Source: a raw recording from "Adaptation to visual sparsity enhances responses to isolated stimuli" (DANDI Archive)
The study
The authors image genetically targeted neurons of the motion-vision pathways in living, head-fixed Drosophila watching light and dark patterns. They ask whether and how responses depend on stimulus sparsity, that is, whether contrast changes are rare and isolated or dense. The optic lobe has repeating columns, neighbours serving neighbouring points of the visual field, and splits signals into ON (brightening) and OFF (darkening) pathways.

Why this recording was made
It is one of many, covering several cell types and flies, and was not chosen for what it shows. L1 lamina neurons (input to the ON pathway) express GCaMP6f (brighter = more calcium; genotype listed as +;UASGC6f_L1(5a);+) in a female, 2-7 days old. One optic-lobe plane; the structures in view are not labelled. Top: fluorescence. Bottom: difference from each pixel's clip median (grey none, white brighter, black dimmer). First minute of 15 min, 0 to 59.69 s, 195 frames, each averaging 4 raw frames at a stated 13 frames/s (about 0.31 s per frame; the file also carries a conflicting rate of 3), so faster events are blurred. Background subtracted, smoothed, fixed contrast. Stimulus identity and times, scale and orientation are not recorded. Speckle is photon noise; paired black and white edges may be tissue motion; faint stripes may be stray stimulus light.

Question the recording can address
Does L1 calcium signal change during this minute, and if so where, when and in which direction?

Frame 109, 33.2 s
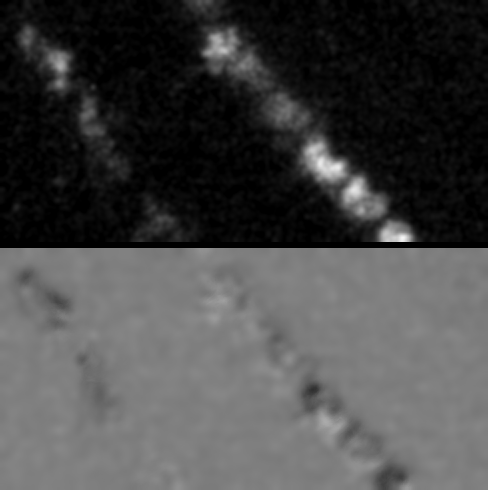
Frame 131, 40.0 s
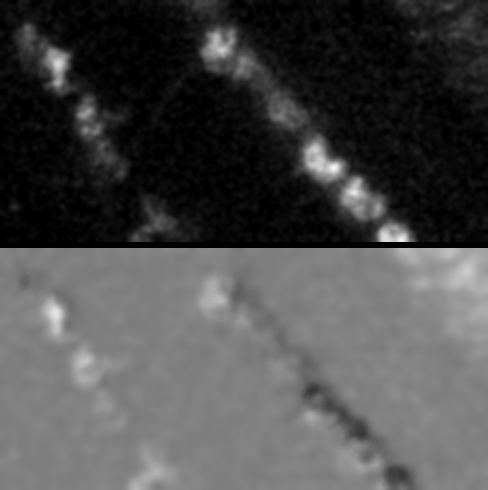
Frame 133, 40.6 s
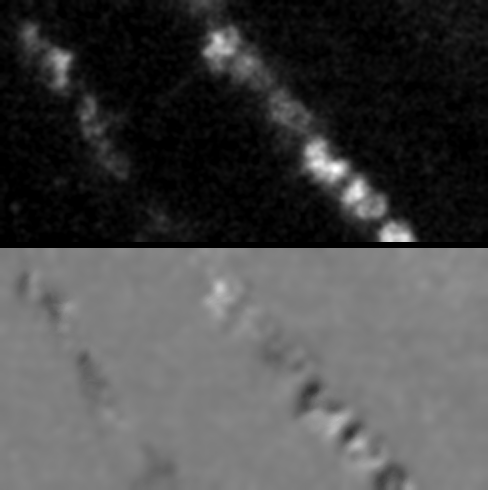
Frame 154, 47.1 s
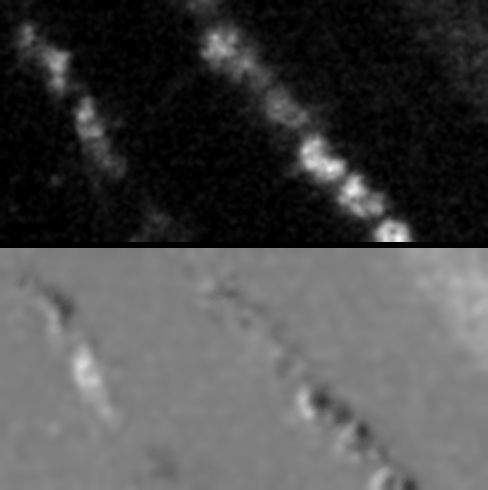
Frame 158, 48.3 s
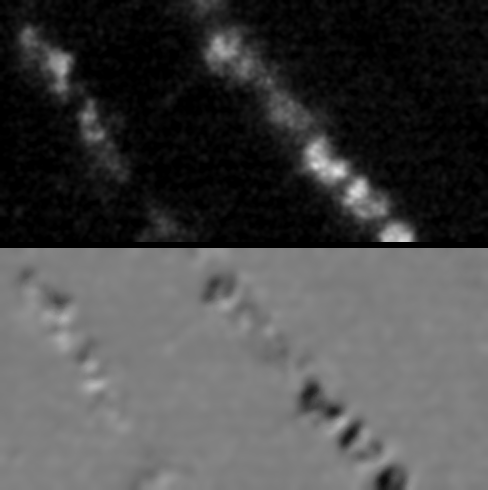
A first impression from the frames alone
The diffuse signal changes its place in the sequence when the sweep reverses, as a retinotopic responder would. When the dimmer row's rise runs from the uppermost terminal to the lowest patch (about 27 and 56.5 s), the diffuse signal peaks afterwards: near 28.0 s, and still growing at 57.2 s. When the rise runs the other way, the diffuse signal comes early: it peaks at 39.7 s before the 40.0 s rise, and starts at 46.5 s before the lowest patch at 46.8 s. A fixed delay behind L1, or general arousal, would keep the same order. A reversing order suggests tissue whose receptive field lies past the lowest patch's end of the row (inference). The background does not account for this tissue. Four sweeps are few, and at 56.3 s its onset overlaps the first columns.

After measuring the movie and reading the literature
Dim tissue beyond L1 maps visual space
In three flies meant to show calcium only in L1 cells, a faint patch of tissue to one side also lights up when L1 cells fire in sequence, and it comes earlier or later depending on which way the sequence runs, as expected of tissue watching its own part of the visual scene.

Two tests that the retinotopic reading needs cannot be run here: alignment to the stimulus record, and anatomy of the labelled tissue. The position of its receptive field is therefore inferred.

L1 carries brightness changes into the medulla, each cell serving one point of the visual field. Two rows of L1 terminals are in view, and beyond the brighter one lies faint mottled tissue. The first reader saw it brighten late when the dimmer row fires top to bottom, and early when it fires the other way.

The shift is real. Over three flies and 14 fly-sweeps, the tissue is 2.0-3.7 frames behind the row in 6 of 6 top-first or unordered sweeps, and between 1.2 ahead and 0.9 behind in 8 of 8 bottom-first ones. The groups do not overlap. 'Early' is too strong as a rule, though: the tissue is clearly ahead in only 4 of 8. In the main movie at 47 s it sits mid-sequence and starts level with the lowest patch.

Support also comes from inside the tissue. Its lower and upper parts swap order with the row in 7 of 7 sweeps with a steep row order, and in 11 of 14 overall. Horizontal progression in the other sweeps is weaker, with one clear counterexample.

A fixed delay or arousal would keep one order. Stray light could reverse it, but other dark areas barely change, and the tissue's fine texture recurs. Sideways movement correlates with the signal over the main clip, but not outside the events, nor in the other two flies. Movement in depth remains untested. Averaging and smoothing blur all structures alike and could not swap their order.

The reader's placing of the receptive field needs revision. Opposing sweeps separate into a common lag of 0.3-0.6 s and a direction-dependent part. The latter is largest when the row's own order is gentle, suggesting a second visual axis rather than a place past the end of the row. The pairing was made after seeing the data.

The tissue is not simply L1. During early flicker it gives a transient at 8 of 8 falls of L1, and in a second fly too, with weaker ones at rises. L1 depolarizes at light offset (PMC8967382), so the tissue prefers brightening or answers both edges. Off-target expression in another neuropil is my guess.

Retinotopy in the optic lobe is textbook knowledge. The nearest papers I opened (PMC8967382, PMC5047565) image L1 terminals or deliberately labelled lobula-plate terminals; in the passages read, neither describes a second signal in an L1 line. The source article could not be opened; its record does not mention it. The interest is modest: a repeated, mostly expected property of unidentified tissue.

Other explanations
1. Fixed delay behind L1, or arousal: predicts one D-minus-row value; observed -1.2 to +3.7 frames, separated by direction. About 2%.
2. Stray stimulus light: could reverse order too. Against: other dark areas changed mostly 1-10 units (one 24) while the corner changed 73-111; recurring mottle. About 5%.
3. Motion or focus: in the main movie D correlates with x-shift overall (r = 0.46), and x-shift is 0.8-2.0 px at the D peaks. Outside events r = 0.07, and the four frames there with x-shift above 1 px read 21-33 against a median of 22; the 5 px jerk gives 17-29; other L1 flies r = 0.05 and 0.06. Stimulus-locked axial shift cannot be tested. About 4%.
4. Different stimulus polarity, speed or wide pooling without a map: not testable without the stimulus record; the progression inside D argues against. About 10%.
5. L1 itself in another compartment: brightening transients argue against; a minority within the main explanation.

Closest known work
Nearest opened: PMC8967382 (passages): L1 GCaMP6f in M1 terminals with moving ON edges; lamina neurons hyperpolarize to light onset. Same cell and sensor; no second tissue in the passages read. PMC5047565 (opened, passages): T4/T5 terminals of the lobula plate as topographic maps of motion direction; deliberate labelling, no comparison with L1 order. PMC6797552 (not opened, opening of the abstract only): second optic chiasm anatomy. Retinotopy of optic-lobe neuropils is established knowledge. What is left as new is only the unlabelled second signal in these L1 recordings.

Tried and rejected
Linear extension of the row past the lowest patch: D's offset is most extreme when row order is gentlest, so it fails. Motion as cause: retested outside events and in two more flies, rejected. Sign agreement of D-row with row slope is only 11 of 14, because a lag is present. Right-left progression in D vs row slope: r = 0.44, same sign 9 of 14, weak. Pixelwise gradients in the other two flies mostly 1-2.5 permutation sd. Derivative correlation of D with L1 was uninformative (that script stopped on an error, redone). One late-locking terminal (La3, rec_16123873, 57 s) was dropped in a check and retimed with a narrower window in a check.
Processing: averaging 4 frames blurs both signals alike and limits timing to about 0.3 s; smoothing and background subtraction act on every frame and cannot reverse order; the one-minute excerpt limits sweeps. A single plane cannot exclude axial movement.

